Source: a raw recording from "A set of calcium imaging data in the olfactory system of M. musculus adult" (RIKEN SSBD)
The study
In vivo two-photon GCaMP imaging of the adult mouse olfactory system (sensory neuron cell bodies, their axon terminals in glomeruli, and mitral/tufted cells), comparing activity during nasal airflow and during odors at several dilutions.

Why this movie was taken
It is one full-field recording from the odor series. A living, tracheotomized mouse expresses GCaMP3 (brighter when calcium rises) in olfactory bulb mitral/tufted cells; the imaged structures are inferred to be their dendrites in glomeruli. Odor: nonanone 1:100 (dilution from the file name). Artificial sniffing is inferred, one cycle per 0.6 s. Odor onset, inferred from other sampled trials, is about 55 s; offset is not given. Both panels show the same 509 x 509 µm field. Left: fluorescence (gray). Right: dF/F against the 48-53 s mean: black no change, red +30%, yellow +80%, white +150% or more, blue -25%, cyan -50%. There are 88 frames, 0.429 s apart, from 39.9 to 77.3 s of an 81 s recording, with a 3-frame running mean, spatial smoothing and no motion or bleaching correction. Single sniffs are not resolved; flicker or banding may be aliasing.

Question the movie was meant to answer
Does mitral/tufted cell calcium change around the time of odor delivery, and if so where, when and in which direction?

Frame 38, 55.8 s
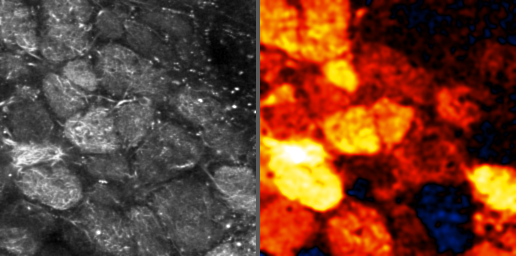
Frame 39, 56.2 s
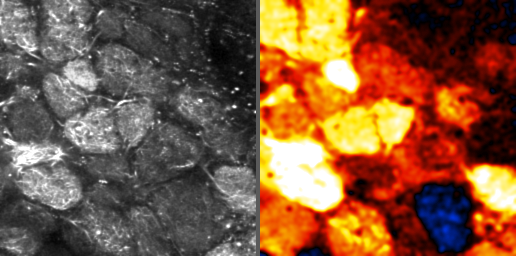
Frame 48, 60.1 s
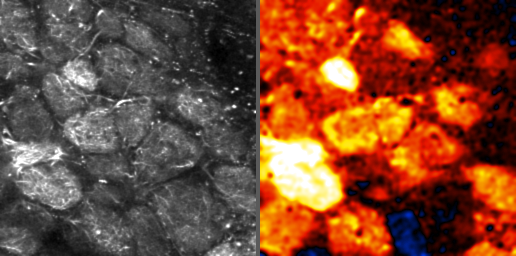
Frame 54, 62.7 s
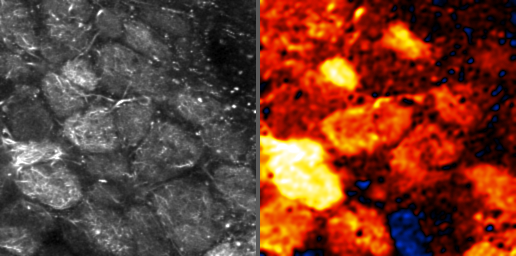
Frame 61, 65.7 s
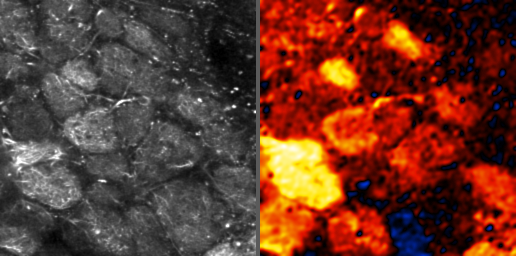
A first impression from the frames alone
One glomerulus reports odor edges: brief dip at onset, rise at offset, near reference between. The whole outline falls to about -10% at 55.8-57.5 s, returns to reference by 58 s while many neighbours stay strongly excited, then rises to about +15% at 68.3-68.7 s and fades over about 3 s. The signal looks like an inverted derivative of the odor pulse rather than sustained suppression. If simple lateral inhibition held it down, the dip should last while its neighbours are active. Fast-adapting inhibition with rebound, a balance of slow excitation against inhibition, or a transient change in sensory firing or airflow at valve switching could each produce both edges. Earlier notes say both edges recur in other trials.

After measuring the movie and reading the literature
One glomerulus marks odor start and stop
In one mouse's olfactory bulb, one of 25 sampled glomeruli dimmed for about two seconds when an odor apparently started, returned near its resting level while its neighbors stayed active, and brightened for a few seconds when the odor apparently stopped, in each of three trials.

First, what could not be tested. There are no air-only trials, no second odor and no second odor duration, sensory input was not imaged and inhibition was not blocked. Odor times are inferred. So the two edges are seen; their cause is not.

Most glomeruli here brighten as nonanone arrives near 55.5 s and fall as it apparently ends near 67.5 s. The large lower-right glomerulus instead drops 12-14% for about two seconds, returns near rest while neighbors stay excited, then rises 16-22% as they switch off. Among 25 hand-placed glomerular discs, 1 shows both edges, the same one in 3 of 3 trials, and 0 of the other 24 do. A finer test in one trial also flags two small patches beside it. Nearly every pixel takes part.

Image processing is an unlikely source. The 3-frame mean blurs timing by about a frame and cannot make opposite edges. The choice of the 48-53 s baseline does not matter. The excerpt keeps every frame from 39.9 to 77.3 s; earlier recording is unseen. Registration changes nothing. Single-plane imaging leaves a small focus change possible, because fine texture decorrelates slightly during odor, but that decorrelation persists between the edges and also occurs in an inactive region. Haze from neighbors has the wrong sign at onset: correcting it deepens the dip to 20-23%. Correction also shows that 'near reference between' holds in this trial, while weak suppression of about 5-12% probably remains in the other two, whose traces also end 8-12% below rest.

The interpretation is partly supported. Steady inhibition proportional to the field fails; adding a slower opposite term of about 2 s does better, yet accounts for only about half the variance. Haze-corrected, the offset step is not larger than the onset dip, which corrects my first version, but it is 2.5-3.2 times larger per unit change in the neighbors, and it overshoots rest by 14-16%. Adapting inhibition with rebound and slow excitation unmasked at offset are not separable here. Receptor suppression and a valve effect remain possible. 'Inverted derivative' describes the shape, not a mechanism.

The nearest paper opened, PMC3578271, reports odor-inhibited juxtaglomerular neurons, 4 of 7 with rebound, and separate OFF cells. PMC6397952 has mitral/tufted cells tuned to concentration decreases; PMC8059884 has suppressed mitral/tufted glomeruli. What may be new is both edges in one mitral/tufted glomerulus with recovery during a long odor. Searches covered titles and abstracts, and the source paper could not be read. I score it as a clean, repeatable new case of a known kind, from one glomerulus in one animal.

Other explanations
1. Fast inhibition plus slower excitation of the same glomerulus, unmasked at offset (about 25%). For: the same two-tau equation fits. Against: no independent sign of the excitation. Not separable here.
2. Receptor neurons inhibited by odor, then adapting (about 12%). For: PMC8059884 found suppressive mitral/tufted calcium nearly always with reduced glutamate. Against: PMC3578271 states that inhibited signals had not been seen in receptor axon terminals. Untested here.
3. Airflow transient at valve switching (about 9%). For: no air-only trial. Against: opposite signs at the two edges and 1 of 25 glomeruli, though odor drive could hide it elsewhere.
4. Motion, focus or haze (about 3%). For: texture correlation falls slightly during odor, and control puncta contrast drops 11-15% at onset. Against: those changes persist or have one sign, whereas the glomerulus goes down, back and up; haze has the wrong sign at onset; 0 of 24 others show both edges.
5. Steady lateral inhibition (about 1%). Against: the dip fades even after haze correction, then overshoots.

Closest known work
PMC3578271 (opened at passages): nearest. Mouse juxtaglomerular neurons, two-photon calcium. OFF cells verified with three durations; INHIBITED cells, 4 of 7 of which rebounded above baseline at odor end; of 91 responding glomerular regions 87% ON, 11% INHIBITED, 2% OFF. Same: inhibition and offset overshoot. Differs: interneurons, synthetic dye, typically 2 s pulses. Left as new: recovery during a roughly 12 s odor and both edges in a whole glomerulus's mitral/tufted signal.

PMC8059884 (opened): glutamate and mitral/tufted calcium in glomeruli; adapting, facilitating, suppressive and biphasic responses. Differs: no offset excitation in the passages read.

PMC6397952 (opened): mitral/tufted spikes selective for concentration increments or decrements. Differs: awake, steps, not glomeruli.

PMC11908152 (opened): suppressed mitral/tufted glomeruli across concentrations. Differs: no offset response in the passages read.

PMC8127944 (opened): allows for rebound in tufted cells (citing Cavarretta 2018, not opened) but omits onset and offset from its tracking analysis.

PMC8275716 (opened) and PMC5517565 (opened): no such pattern in the passages read.

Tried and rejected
- Motion: registration left both edges.
- Focus: texture correlation falls modestly in the glomerulus and in an inactive region; it stays low between the edges, so it does not follow the down-back-up trace. Not fully excluded.
- Haze: correction deepens the dip and keeps the rise. Pixelwise slopes are -0.27 to -0.34 onset, -0.01 to -0.09 mid, +0.21 to +0.37 offset.
- Chance: baseline tile nulls 0, 1 and 9 of 3584; 8-10 of 256 real tiles hit, all inside the glomerulus.
- Steady or lagged inhibition by the field: cross-validated R2 -0.10 and 0.05; filtered derivative 0.30.
- My earlier statement that the offset rise is at least as large as the dip does not survive haze correction; withdrawn.
- The core's half-rise at offset leads the field's half-decay by about 0.5 s, but that is about one frame after a 3-frame mean; not claimed as a lead.
- Offset rise alone is not unique: the disc at (167,103) rises in main and other3 though excited at onset, (22,175) rises weakly in other2 and other3, and (65,122) in other2. The neighbor near (237,148) is suppressed mid-odor without an offset rise in main and other3.
- Other2's texture control was unstable (+14%).

